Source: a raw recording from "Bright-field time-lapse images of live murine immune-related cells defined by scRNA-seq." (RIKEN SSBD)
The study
The depositors filmed single live mouse cells in bright field, then isolated each with an automated cell picker and profiled it by single-cell RNA sequencing, which gave its type. One set covers three cell lines (T cell, leukemia, hematopoietic progenitor), the other primary blood mononuclear cells.

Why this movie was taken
It is one recording of many, collected to pair live-cell images with sequencing-defined types; it was not chosen for any event and may be uneventful. It shows one cell typed as the T cell line, imaged in a mixture of the three lines (inferred from the file name). No treatment or control is recorded; medium, temperature and substrate are unknown. Greyscale transmitted light, 20x objective, one focal plane, no fluorescent marker: brightness is optical contrast and depends on focus. 30 frames, 1 min apart, 0 to 29 min. The field is 32 x 32 µm, enlarged 4x from 100 x 100 pixels (0.08 µm per pixel as shown), so fine detail is limited. The crop appears re-centred on the cell in each frame (inferred), so travel across the dish cannot be read. Contrast is fixed; no frames were dropped or averaged.

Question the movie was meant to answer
What do the outline, size and internal texture of a cell of this type look like, and do they change over 29 minutes?

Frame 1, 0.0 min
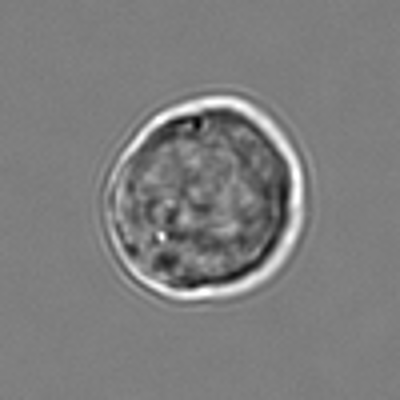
This is one mouse T cell line cell, alive and at rest in shape. A cell like this is mostly nucleus, wrapped in a thin layer of cytoplasm holding mitochondria, lysosomes, lipid droplets and a Golgi beside the centrosome. Under the membrane, an actin-myosin cortex sets its form: in other lymphocytes, even tension keeps the cell round, whereas local actin assembly or cortical weakening gives ruffles, blebs, or a leading edge and a trailing uropod. The recording asks how stable that form and the internal texture are over 29 minutes, before sequencing gives the cell its type.

The cell is about 15 µm across (15.9 by 14.8 µm), roughly twice a resting primary mouse T lymphocyte, as expected of a growing, cycling line. It has not polarised: the outline is nearly round with a few gently flattened sides, and no distinct protrusion stands out. Along one flank, about a sixth of the periphery, the edge thins and pales, so a low bleb, a thin margin or local defocus is possible there. The edge is sharp elsewhere and the interior textured, which suggests an intact cell but doesn't prove viability. Dense spots and one highly refractile granule cluster near that side, probably vesicles or lipid droplets in thicker cytoplasm next to an off-centre nucleus, while another dense granule lies under the membrane well away from them. The nuclear border isn't clearly resolved, so cell-cycle stage stays open; I see no furrow or obvious metaphase plate.

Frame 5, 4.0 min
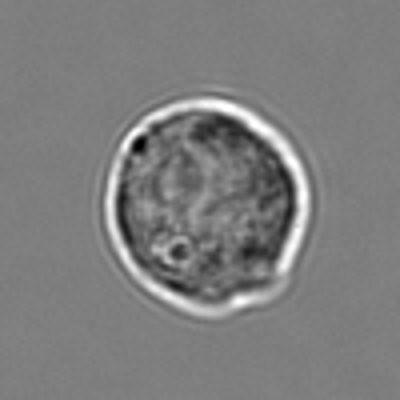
The T cell's cortex is active: its outline is repeatedly remodelled, so the "at rest in shape" reading from the first frame was too strong. A shallow notch with a low bulge beside it appears on one flank at 1 min and has smoothed out by 2 min. The cell then turns more angular, and by 4 min it carries a small, soft-edged lip beside a dent. Local actin assembly could push out such a ruffle, or pressure could raise a bleb where the cortex is weak; one-minute sampling can't separate them. Neither bulge has become a lasting front, so I see no stable polarity. Mean width dips to about 14.9 µm at 3 min, when the bright edge is also thinnest, and reaches 15.9 µm at 4 min, so a shift in depth probably adds to any real change.

The cell probably also turns in the plane of the dish between 1 and 2 min. A dense granule under the membrane swings about 40° round the periphery, some 4–5 µm, while the refractile granules on another side turn the same way by about 25°. Transport of the dense granule alone would not move both. Its brief switch to bright at 3 min, if it is the same one, is probably focus. A faint ring lies beside the refractile granules at 1 min, and a ring-like vesicle about 2 µm wide is clear at 4 min, but may only have come into focus.

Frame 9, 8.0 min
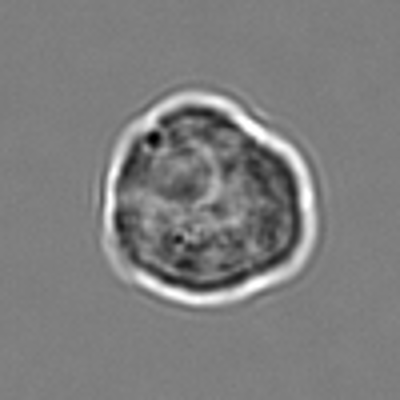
The T cell keeps remodelling its cortex, and bulges come and go without settling into a leading edge. The lip seen at 4 min is gone a minute later, when the adjacent flank bulges beside a sharp notch. By 6 min a pale, granule-poor dome stands on the other side of that same notch. The notch fills in with a blurred edge at 7 min, then sinks again close by at 8 min, when the outline has several low lobes and overall size has changed little. Cortex near the notch may therefore be contracting repeatedly and pressing contents out to either side of it. A dome with few granules fits a bleb, where pressure lifts membrane off weakened cortex, but actin-driven ruffling remains possible. The shift could also be one bulge travelling round the periphery, as in the circus movements of other cells, or separate bulges.

Two dense granules end close to where they began, so net in-plane rotation of the whole cell is unlikely over this interval. The "ring-like vesicle" of my last note was probably one of these granules out of focus. A smooth, rounded region about 5–6 µm wide is now bordered by a clear arc, possibly a nuclear lobe or a vacuole.

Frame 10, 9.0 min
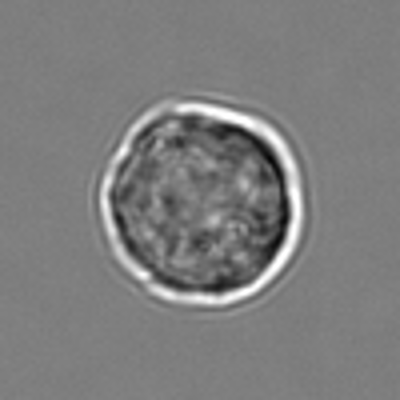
The T cell rounds up within this minute: the lobes of 8 min are drawn back and the dents between them fill in, leaving a nearly circular outline with a flattened flank and a few slight kinks. The projected width falls only slightly, by about 0.5 µm, so this is more likely the bulges' contents returning to the cell body than a real loss of volume. Actin and myosin rebuilding under bleb membrane would pull it in this way, as in other blebbing cells; ruffles collapsing as their actin disassembles would look similar. Bulging therefore looks episodic, with no front surviving it.

Both dense granules and the arc around the smooth region disappear together, replaced by fine, even mottling. Their joint loss suggests that the cell rolled or shifted in depth, rather than that each structure dissolved. The arc's brief visibility leaves nucleus versus vacuole unresolved, and this texture change is not evidence of nuclear reorganisation.

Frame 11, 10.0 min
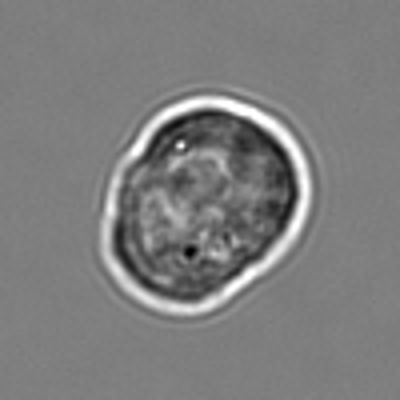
The T cell leaves its round phase within a minute, lengthening along one axis and pinching slightly across the other. It is now about 17-18 µm long and about 14 µm across a shallow waist marked by two roughly opposite dents. Because one axis grows as the other shrinks, the cell has probably redistributed its contents rather than swelled: cortical actomyosin may be tightening at the waist while the broad lobes on either side bulge. The recovery at 9 min was therefore only a pause. Paired dents could suggest an early cleavage furrow, but they are shallow and I see no separated chromosome masses, so another transient deformation is likelier.

Two compact granules reappear, one bright near a dent and one dark across the cell, and an arc again borders a rounded region about 5 µm wide. Their joint return supports a shift in depth at 9 min over dissolution, although I can't prove they are the same structures. Their opposite contrast probably reflects different depths, not necessarily different contents.

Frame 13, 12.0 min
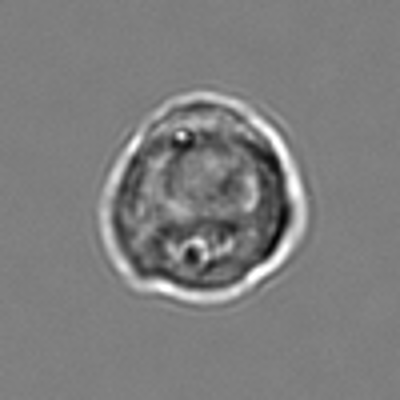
The T cell has abandoned its waist and thrown out new bulges elsewhere, so the paired dents were not a cleavage furrow, which would be expected to deepen. It is nearly round at 11 min; by 12 min it has a tapered, rounded-triangular outline, with a broad pale cap at its narrower end and a small lip beside a notch at the opposite end. The cap contains few granules and has a darker inner border, which fits a bleb lifted off the old cortex, though a ruffle is possible. Size barely changes, and one minute is too short to call the taper polarity.

The prominent granules and rounded region fade at 11 min and return at 12 min, the granules almost where they were at 10 min. That favours a reversible depth shift over the rolling I suggested at 9 min, and focal shifts may exaggerate both round phases. The rounded region, now about 6–7 µm wide with granules crowded outside it, looks more like nucleus than vacuole, but remains unproven.

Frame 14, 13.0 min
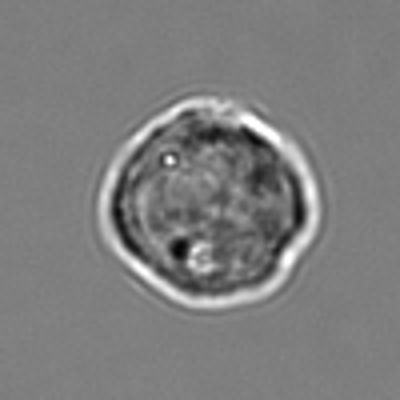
The T cell draws in its broad cap within a minute and bulges on another flank, so the taper of 12 min was not the start of polarity. The granule-poor zone has narrowed, and dark, dense material now lies close beneath a short, irregular stretch of edge. In other cells, a retracting bleb wrinkles as actomyosin reassembles under its membrane, which would fit, although a collapsing ruffle could look the same. The small lip and its notch are smoothed out, while a new dent now sets off a low lobe on the opposite lower flank. The cell widens by only about 1 µm as its long axis shortens slightly, again suggesting redistribution rather than swelling.

The bright and dark granules, if the same ones, end about 2.5 µm closer together, which re-centring cannot explain. Cytoplasm flowing back from the cap probably carried the bright one inward, but tilting could also foreshorten the gap. The rounded region's border blurs, leaving its identity as nucleus unproven.

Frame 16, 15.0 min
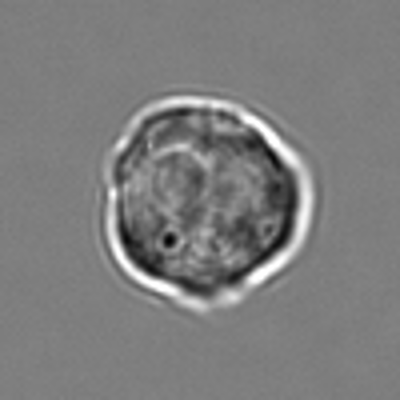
The T cell sends out its thinnest projection so far, then loses it within a minute. At 14 min the body is nearly round except for a small peak at the old cap site, while a faint, uneven flap about 3.5 µm wide and 2 µm long stands out near the former dent. Its low contrast and lack of a smooth dome point to a thin actin-driven ruffle, so blebs are probably not the only bulges here; an out-of-focus bleb could look similar. By 15 min the flap has gone. A blunt peak lies about 4 µm along the edge, perhaps the same activity travelling, and a new notch opens beside a broad lobe on the far side. Cell size barely changes and no front persists.

The bright granule and the pale, ring-like body fade at 15 min, while the dark granule stays put and sharpens. They probably sit at different depths. The arc around the rounded region returns, still without proving it is nucleus.

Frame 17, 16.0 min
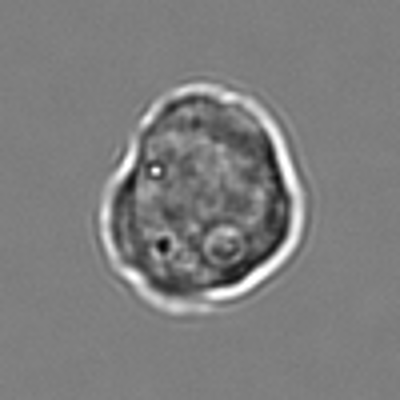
The T cell squeezes its shoulders and pushes out new lobes, becoming pear-shaped within a minute. It narrows by about 2 µm just below its tapered end and lengthens by about 1 µm, while its widest part stays near 16 µm, so contents have probably shifted rather than volume changed. A dent now separates the narrow lobe from a low side bulge. That bulge is a granule-poor crescent about 2 µm deep with a fairly straight inner border, which fits membrane lifted off older cortex in a bleb, though a ruffle isn't excluded. The blunt peak of 15 min has spread into a broad, shallow lobe. Earlier tapers vanished quickly, so this one is not yet evidence of polarity.

The bright granule and the ring-like body, now about 3 µm wide, are sharp again, while the dark granule has barely moved. Their return favours a depth change over dissolution. Graininess inside the ring suggests a vacuole or large endosome, but defocus could mimic this. The arc around the rounded region fades again.

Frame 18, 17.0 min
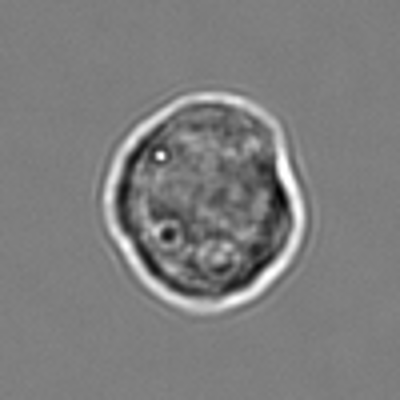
The T cell draws in its side bulge within a minute and loses the pear shape, so this taper too led to no polarity. The granule-poor crescent disappears and the squeezed shoulder fills out into a smooth curve, while the opposite flank dents below a new low lobe. The long axis shortens by about 1 µm and the broadest part changes by less. As in earlier episodes, the cortex probably recontracted at one site and gave way at another, as expected of a bleb cycle, though ruffle collapse remains possible.

The contents move unevenly. The bright and dark granules each shift about 1 µm toward the narrower end, while the ring-like body moves about 1 µm the other way. Re-centring cannot cause opposite movements. The ring also ends more than 1 µm farther from the bright granule, and rigid turning in the plane would have kept that distance fixed. Local cytoplasmic flow driven by the shape change is likelier, but tilting could contribute. The ring's interior now has a bright centre and a dark crescent, perhaps because its depth changed, so whether it is a vacuole or endosome stays open.

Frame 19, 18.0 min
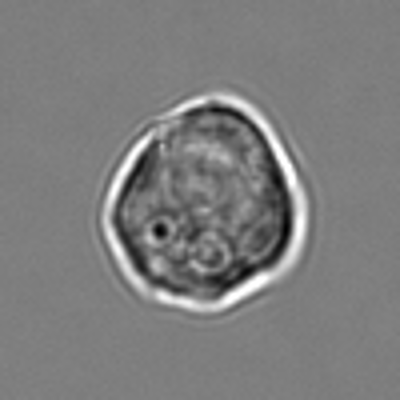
The T cell fills in the flank dent of 17 min within a minute, absorbing its low lobe into a nearly straight side, while its cortex deforms elsewhere. The outline becomes angular: the narrower end sharpens, and a shallow dent opens between two corners at the broad end. Overall dimensions hardly change, so contents have again been redistributed. On the shoulder near the bright granule's former position, the edge breaks into a small, faint, grainy overlap, perhaps a membrane fold or the start of a ruffle or bleb. It is too small to tell which, and no front has formed.

The bright granule vanishes, leaving at most a faint speck, while the dark granule and the ring-like body stay sharp. Local displacement in depth beside the disturbed cortex is therefore likelier than a whole-cell focus shift, though tilting or dissolution isn't excluded. The granule and ring move together by about 0.7 µm, which re-centring could explain, so the opposing flow suggested at 17 min did not continue. The ring's interior keeps changing, and its identity stays open.

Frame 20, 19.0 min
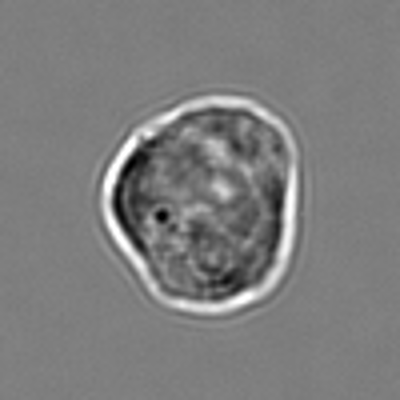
The T cell shifts its bulging across one flank within a minute: the shoulder of its formerly narrow end swells outward by about 1 µm, while the side below draws in by a similar amount and flattens. The opposite lower flank also draws in by nearly 1 µm and straightens. The sharpened end therefore becomes broad and blunt, the shallow dent at the opposite end largely fills in, and overall dimensions change little. The cell has probably contracted its cortex along the two flattened sides and pushed contents into a softer shoulder. That shoulder is rounded and fairly pale, which fits a low bleb, though it has no distinct inner border. The small fold of 18 min develops no further; only a kink remains, about 2 µm along the edge if it is the same feature.

The dark granule moves about 1 µm toward the blunted end and loses its halo, while the ring-like body blurs, probably from depth changes. An arc again borders a rounded region, now beside a new bright patch, but neither establishes the nucleus.

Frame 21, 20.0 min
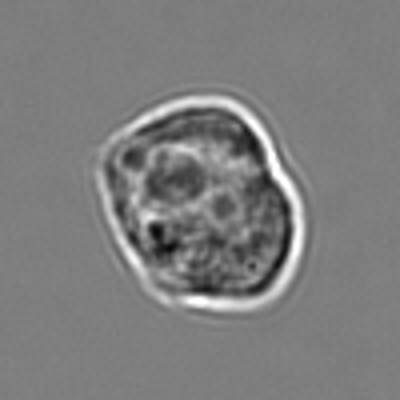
The T cell draws in the shoulder that swelled at 19 min, by about 1.5 µm, and bulges on both sides of the body: a corner grows about 1 µm outward near the kink left by the earlier fold, and the flank below the shoulder fills into a lobe by about 1 µm. A notch now separates shoulder from lobe. The long axis swings by about 70° to join the corner and the new lobe and lengthens by nearly 1 µm, while the narrowest width falls to about 14 µm. Cortical contraction has therefore probably pushed contents into softer stretches on either side. The new corner is faint-edged and could be a low bleb or a ruffle.

Several rounded bodies come into view together: one about 4.5 µm wide with a bright rim, and two nearer 2 µm, one close under the new corner. Tilting or a depth shift explains this better than formation within a minute. Vacuoles or large endosomes fit, although the largest could be a nuclear lobe; this weakens my 12 min preference for nucleus, since similar arcs may border vacuoles. The dark granule moves about 1 µm away from the new corner, and dense material appears beside it.

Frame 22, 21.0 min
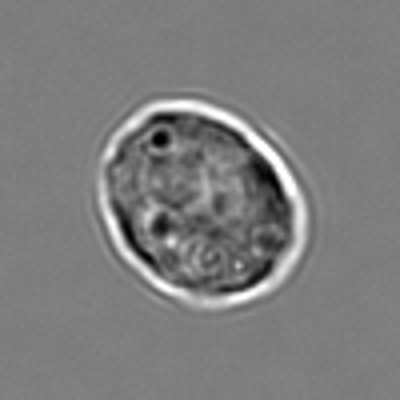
The T cell smooths itself again, drawing in both the corner and the lobes of 20 min to become an oval about 17 µm by 14 µm. The notch between shoulder and lobe fills into a gently curved flank, and only a slight kink remains beside the former corner. The cell keeps its long axis, so it is smooth rather than round, and its projected area falls by only about 5%. The cortex has probably recontracted around the periphery and returned the bulges' contents to the body. As after earlier bulging episodes, no bulge survives as a front.

The large rounded body loses its bright rim, while a compact dark granule about 1 µm wide appears roughly 2.5 µm from the smaller body that lay under the corner. If they are the same object, that body was a defocused granule rather than the vacuole or endosome I favoured. Elsewhere, bright specks replace dense material beside the long-lived dark granule and a dark dot near the opposite flank. These joint changes support a depth shift over new contents, and mean my bright and dark labels do not reliably separate granule types.

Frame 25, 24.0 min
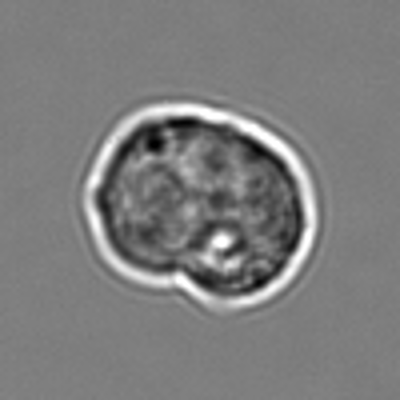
The T cell caves in on one flank, then bulges on the other, ending as two unequal lobes separated by a notch. At 22 min a shallow dent opens along the formerly smooth flank, and across the cell the edge becomes faint and doubled, probably a thin fold or ruffle. That second site is weakly indented at 23 min. By 24 min the first dent has filled in, while a smooth, granule-poor lobe swells about 1 µm outward and the notch beside it sinks by about as much. Contraction at the notch could have forced contents into soft cortex, as in a bleb. Projected area rises by about 6% in that last minute and the edge looks thicker, so flattening or a depth shift may add to the redistribution. The notch is one-sided, so I don't read it as a cleavage furrow.

A ringed body near the notch becomes a bright cluster, then a compact refractile granule. If it is the same structure, focus explains the change, and the vacuole or endosome I favoured at 16 min was probably defocused granules. The dark granule of 21 min barely moves, while the other fades. A rounded region about 5 µm wide stays traceable, making nucleus or nuclear lobe somewhat more plausible, but unproven.

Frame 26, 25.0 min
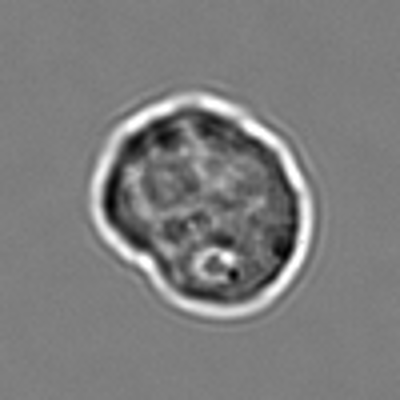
The T cell draws in the lobe that swelled by 24 min and spreads the lobe on the other side of the notch into its place. The notch becomes shallower and sits about 3 µm further along the edge, so the boundary between contracting and bulging cortex has probably travelled rather than healed. A cleavage furrow would be expected to deepen in place. The cell narrows by under 1 µm across and lengthens by about 1.5 µm at right angles, with a low peak opposite the expanding lobe, which again fits redistributed contents.

The compact refractile granule now lies on the rim of a ring about 3 µm wide, with a sharp dark dot beside it. Seeing ring and granules together weakens my 24 min view that the ring was only defocus: a vacuole or endosome with attached granules is possible again, as is a ring-shaped granule cluster. The long-lived dark granule blurs, and the rounded region's border becomes fainter, leaving its nuclear identity unproven.

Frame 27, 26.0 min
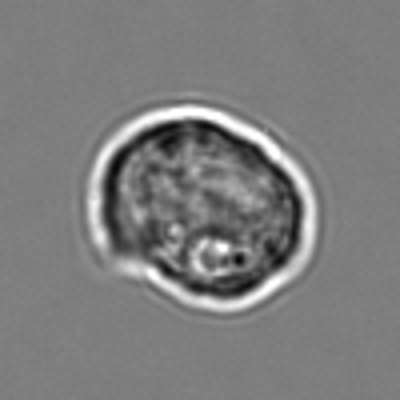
The T cell reverses its bulging around the notch: the flank that had drawn in by 25 min swells about 1–1.5 µm outward, while the neighbouring lobe flattens by nearly 1 µm. The notch itself stays within about 1 µm of its former place, so the travelling boundary I proposed at 25 min has at least paused. The swelling flank is smooth and granule-poor, as expected of a bleb filling over weakened cortex, but its corner is faint and blurred, so a thin ruffle or an out-of-focus edge is possible. The cell widens by about 0.5 µm and shortens by about 1.5 µm at right angles as the opposite peak rounds off, again fitting redistributed contents.

The ring-like body and its bright granule persist together, favouring a real vacuole, endosome or granule cluster over a focus artefact. The dark dot moves about 1 µm relative to them and now lies just outside the ring, so it is probably a separate granule. The rounded region's border is lost, leaving the nucleus unidentified.

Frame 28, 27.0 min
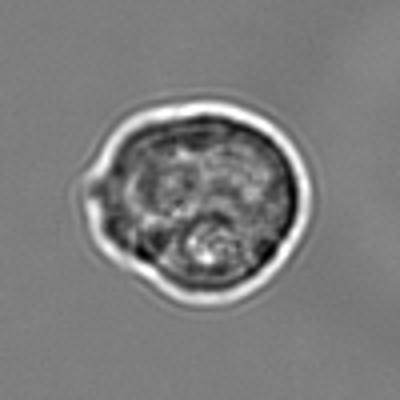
The T cell rounds out most of its surface within a minute while a new small disturbance opens on the far side of the flank that swelled at 26 min. The old notch softens into a shallow dent as its faint corner draws in, and the flattened upper shoulder across the cell fills out by a little under 1 µm, with overall dimensions barely changed. About 9 µm along the edge from the old notch, and about 5 µm beyond the faint corner, the outline now breaks into a faint peak with a tiny cleft. This could be a membrane fold, a young ruffle, or two low blebs meeting. At that distance it more probably arose separately than travelled from the notch, though one minute can't settle this. The one-sided notch again fails to deepen as a cleavage furrow would.

The ring opens into a loose group with two bright specks, and the dark dot disappears. That weakens my 26 min case for a single vacuole and favours clustered granules, though tilting could contribute. A rounded, dark-edged region about 5 µm wide reappears, still unproven as nucleus.

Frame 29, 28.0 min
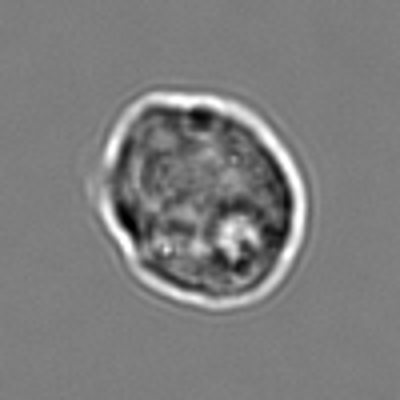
The T cell draws in its disturbed flank and pushes its neighbouring shoulder into a low, angular lobe, changing its long direction within a minute. It narrows by about 1.5 µm and lengthens by about 1 µm at right angles, so contents have again probably been redistributed. The cleft peak of 27 min is gone, leaving a faint wisp just outside a newly continuous edge. This favours a thin fold or collapsing ruffle over two meeting blebs, though an out-of-focus bleb remnant could look similar. Dense material beneath the nearby shallow dent might mark cortical contraction, but could equally be displaced cytoplasm.

The loose granule group becomes a brighter, lobed cluster about 3 µm wide and, if it is the same one, moves about 2.5 µm away from the retracting flank. Inward flow would fit, as would tilting, and a separate refractile granule comes into view beside it. The pale arc bordering the rounded region persists, but its far border blurs, so the nucleus remains unproven.

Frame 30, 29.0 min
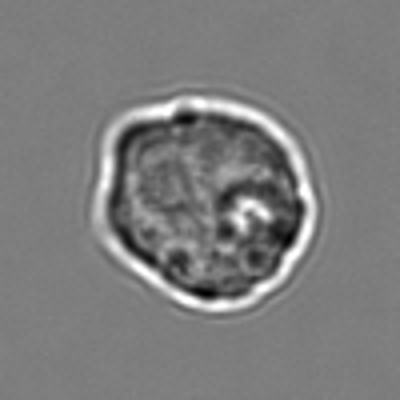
The T cell probably turns by about 20–30° in the plane of the dish within this minute. Its outline and internal mottling both match the previous minute best after such a turn, and the mottling still does when the bright cluster is left out. The angular shoulder lobe of 28 min has therefore been carried round and broadened into a corner rather than replaced by a new bulge. The site of the wisp now forms a second low corner, as if soft cortex were filling there again. A dense patch under the edge, now beneath a kink, turns less, so the cell has not turned as a rigid body. Cortical contraction, adhesion or drift of the medium could drive the turn; nothing here shows which. The short axis also widens by about 1 µm while the long axis keeps its length. Projected area therefore rises by about 6%, which redistribution within the plane cannot explain, whereas flattening or a depth change could.

The lobed cluster sharpens into a bright horseshoe just over 2 µm from its former position, mostly as expected from the turn. Dark granules come into view around it and one lies near where the refractile granule would have been carried, so tilting or a depth shift probably contributes. A rounded region about 4–5 µm wide remains unproven as nucleus.

Over 29 minutes, cortical remodelling continues without lasting polarity or division. Projected area averages about 10% more in the last five frames than in the first five, but swings between single minutes reach 14%, so growth is not shown. The changing internal texture reflects organelle movement, turning and depth together, which one focal plane cannot separate.

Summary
This T cell line cell keeps its form through a contest between internal pressure, actin assembly and a contractile cortex. None of these is labelled, so the mechanism is inferred. Most bulges rise and are drawn in within about 1–2 minutes, close to the 1–2 minutes blebs take to retract in other cells [PMC4632591]. The activity then moves to other sites, although notches recur or last at nearly one place from 5 to 8 min and from 24 to 27 min. The cell is nearly round at 0 min, has several lobes by 8 min, rounds up at 9 min and forms a brief waist at 10 min. A granule-poor cap at 12 min fits a bleb, while a thin flap at 14 min looks more like a ruffle. The cell turns pear-shaped at 16 min, angular at 18 min and a smooth oval at 21 min. It is notched into two unequal lobes at 24 min and still has corners at 29 min. The notch never deepens as a lasting furrow would, and no front or uropod lasts. Granules, ring-like bodies and a rounded region come and go, partly by movement, partly by changing depth. Part of the movement is probably turning of the whole cell, by about 30° between 1 and 2 min and 20–30° between 28 and 29 min.

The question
The movie answers this partly. The outline is answered clearly: it is mostly sharp and near-round, but irregular, and is reshaped every minute without lasting polarity (0, 12, 18, 24 and 29 min). The cell measures about 16 by 15 µm at first, 18 by 15 µm at 24 min and 17.5 by 15.7 µm at 29 min. Its projected area averages about 185 µm² over the first five frames and 204 µm² over the last five, a rise of about 10%, while single-minute swings reach 14%. The texture is mottled, with a few prominent granules, and changes often, but one focal plane cannot separate rearrangement from depth. The nucleus is never identified. One cell cannot show what is typical of the type. Another recorded cell of the line has nearly the same size and is reshaped in the same way while its area falls by about 6%, and another is only about 13 µm across. The wandering bulges are therefore not peculiar to this cell, whereas its size and slight widening may be.

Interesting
1. Bulging wanders round the periphery without polarising, yet some notches stay put for minutes. This could be spontaneous cortical instability, or searching by a poorly adherent cell. I am confident of the wandering but not of the cause. Partial loss of Arp2/3 makes primary mouse T cells bleb [PMC7028084], so branched actin here may hold membrane to cortex. Imaging labelled actin, myosin and membrane every few seconds, with and without myosin or Arp2/3 inhibitors, would separate blebs from ruffles.

2. A group of refractile granules and ring-like bodies recurs away from the rounded region (12, 18, 24 and 29 min). It could be lysosomes, endosomes or lipid droplets gathered near the centrosome beside the nucleus. I have moderate confidence in the recurrence and low confidence in the identity. Dyes for DNA, lysosomes and lipid, a centrosome marker and z-stacks would test it.

3. The cell's outline looks wider late in the recording. This could mean flattening, swelling, growth or only defocus, since 29 minutes is short for visible growth and the apparent size follows edge sharpness at some times (smallest at 3 min, when the edge is thinnest). My confidence in a real size change is low. Three-dimensional volume imaging, with osmolarity and temperature controlled, would distinguish these.

